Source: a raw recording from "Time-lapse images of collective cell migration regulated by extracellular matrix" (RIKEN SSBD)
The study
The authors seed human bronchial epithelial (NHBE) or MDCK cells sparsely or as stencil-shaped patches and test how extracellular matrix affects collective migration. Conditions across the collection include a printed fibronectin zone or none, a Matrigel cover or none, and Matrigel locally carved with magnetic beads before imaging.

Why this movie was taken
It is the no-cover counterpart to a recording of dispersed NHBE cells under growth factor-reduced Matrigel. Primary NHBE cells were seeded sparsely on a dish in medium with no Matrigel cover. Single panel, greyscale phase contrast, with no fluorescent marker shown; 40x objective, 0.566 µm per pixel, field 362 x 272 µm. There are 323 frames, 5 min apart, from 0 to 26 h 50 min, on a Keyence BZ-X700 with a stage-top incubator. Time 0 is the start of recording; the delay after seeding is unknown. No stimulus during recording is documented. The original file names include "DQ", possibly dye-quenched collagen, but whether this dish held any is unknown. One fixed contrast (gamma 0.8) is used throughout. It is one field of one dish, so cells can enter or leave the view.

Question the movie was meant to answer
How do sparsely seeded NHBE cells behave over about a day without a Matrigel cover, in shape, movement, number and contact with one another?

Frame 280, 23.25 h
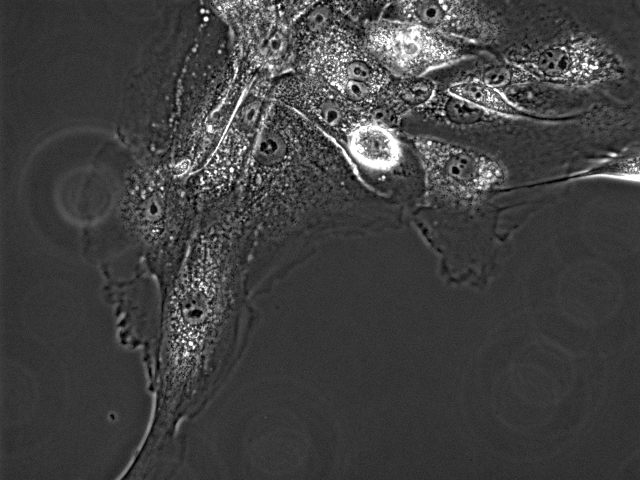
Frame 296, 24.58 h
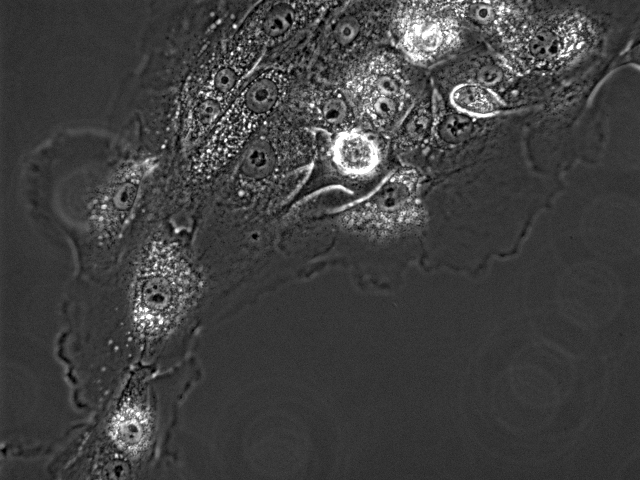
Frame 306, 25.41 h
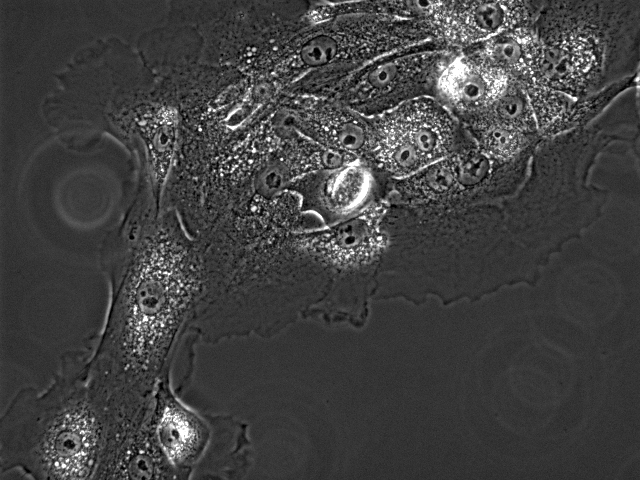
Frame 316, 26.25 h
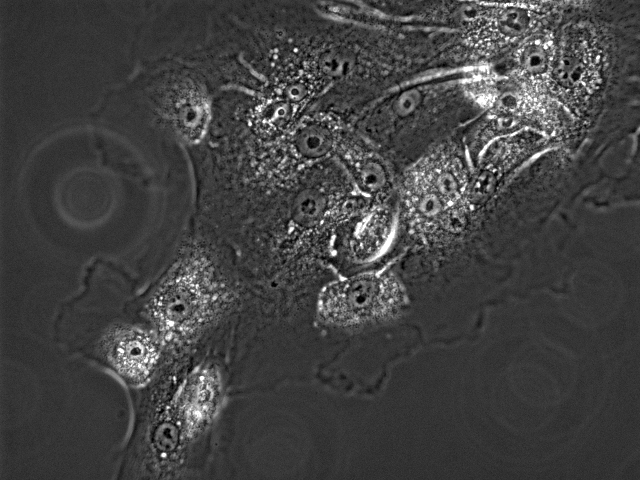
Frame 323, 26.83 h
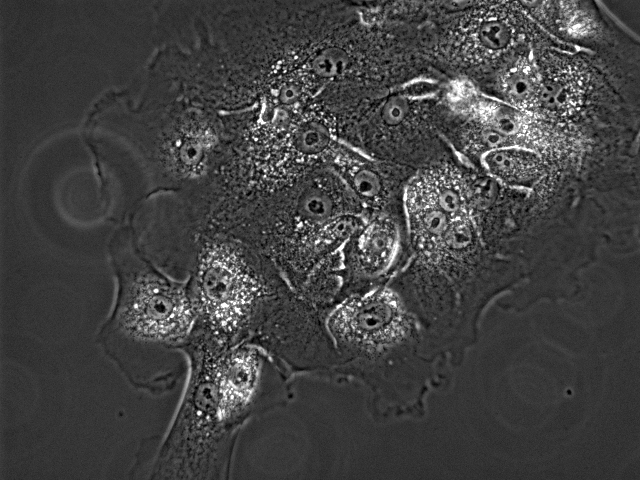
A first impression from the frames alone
A smooth cell border becomes scalloped, with granule-filled lobes bulging toward the rounding cell. Frames: the fairly straight bright border of 23.00-23.75 h folds into curved bands by 24.50 h, then shows several rounded, bright-edged lobes at 25.25-26.00 h that are still present as a jagged line at 26.83 h. The granular side bulges into the clear zone around the rounded cell. Inference: the border may buckle as the clear zone loses area, or the resident may advance as separate lobes between remaining adhesion points. Neither ordinary ruffles nor a taut arc explains this shape.

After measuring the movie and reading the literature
A straight cell border becomes scalloped
On one border between a spread airway cell and a neighbour that had rounded up, a straight edge broke into two or three curved lobes separated by notches; the shape is seen, but whether it is pulled, pushed or an overlap is untested.

One border, one event. In the uncovered dish a spread bronchial cell borders a neighbour with a bright, rounded body and a thin clear skirt. Of three bright-bodied cells touching neighbours in the main-movie frames viewed, one shows this, and no such border was seen in the Matrigel-covered movie apart from a brief pair of cusped arcs between spread cells.

What is seen: a nearly straight line at 23.3 h (contour 1.03 times chord) becomes, by 25.25-25.8 h, two lobes meeting at a notch, and ends as a jagged line of about two or three small lobes. The dish does not drift, and sharp frames on either side of focus dips agree.

The first description needs correcting. The border breaks near frames 285-289, well before 304, and two tongues flank a deep cleft by 295-299. The cleft closes. The lower lobe narrows from 26 to 8 um between frames 300 and 311 at a depth of mostly 3-5 um, so it gains no steady depth but looks more bulged for its width. It is smooth before it becomes granular. The neighbour's halo is already fading by 25 h, so it is flattening rather than rounding. At 316-318 the line is reduced to a short segment and then lobed again.

What caused it is untested. I had favoured bays pulled between anchored points. A direct test went against fixed anchors: the cusp moved about as far as the lobe crown (12.5 against 13.5 um, frames 298-304; 17.3 against 12.8 um, 311-314). Twelve of 16 lower-lobe traces are close to circular, but only 5 of 10 upper-lobe traces are, and some poor ones are tracing failures. Radius rises with width (rho 0.94), as in known contractile arcs (PMC8391736), but this is one lobe followed over time, and most narrowing lobes would do the same. Retracting bays between slipping contacts (about 0.40) and active tongues of the resident (about 0.33) are not separated. Length-conserving buckling fits poorly, since the traced contour halves between 298 and 304 (approximate). Overlap cannot be judged in one focal plane (about 0.15).

The source paper, in the parts read, describes clustering and meandering and not border shape. Curved contractile edges and junctional lamellipodia are already in print in other cells. This is a real shape change of modest interest, with its mechanism open.

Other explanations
(a) Active advance of the resident as separate tongues, ordinary or cryptic lamellipodia: about 0.33. For: the lower tongue is smooth first and granular later; it becomes relatively more bulged; the cusp is not fixed. Against: no steady gain in absolute lobe depth after 300. May coexist with the best explanation.
(b) Compressive buckling of a border of conserved length: about 0.08. Against: whole contour 69.8 to 34.7 um while chord stays 27-30 um, 298-304. The traces are approximate at the cleft and endpoints were chosen by hand; 301 reads higher (58 um). Buckling at 285-289 was not measured and is not excluded.
(c) Overlap: the line is the edge of an overlying fold: about 0.15. For: paired bright lines flank the lower lobe at 295-306. Needs z-sections; not testable here.
(d) Halo refraction alone: about 0.04. Against: a clear zone separates line and halo, and the lobes persist while the halo fades.

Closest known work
PMC8391736 (opened, keyword passages) is nearest for shape: circular invaginated arcs between adhesion sites, radius rising with spanning distance. Same: curved bays meeting at points, smaller radius at smaller width. Differs: single U2OS cells on micropatterns, fixed anchors, labelled myosin; here one unlabelled cell-cell border with moving cusps.
PMC7815704 (opened, passages): junction-associated intermittent lamellipodia at weakened endothelial junctions; nearest to the protrusion rival. Differs: endothelium, VE-cadherin, labels.
PMC8784505 (opened, passages): cryptic lamellipodia in MDCK; scallops not mentioned in passages read.
PMC11175506 (opened, passages): Drosophila junctions buckle into lobules as they grow; here the contour shortens.
PMC6119192, PMC4947187: abstracts only. What is left as new: only the setting, one bronchial border beside a cell that is flattening again.

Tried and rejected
Fixed-cusp pinning: tested, not supported. Resident-nucleus tracking slid off the nucleus, so motion is only in the dish frame. Rounded-cell tracking after about 306 jumped to a neighbour. Drift from the lower-left speck failed because cells covered it; the empty lower right was used. Traces near the cleft (297-302) and at 308, 310, 312, 313, 314 are unreliable in part. The first circle fits for the upper lobe at 304 (rms 1.6 um) improved to 0.20 um once ends were kept off the cusp.
Could processing produce it? No projection or averaging is documented; frames are single-plane phase contrast at one contrast setting, in an AVI. This does not plausibly create lobes in many consecutive frames, but one plane can hide overlap, halos thicken edges, and 5 min sampling misses faster motion.

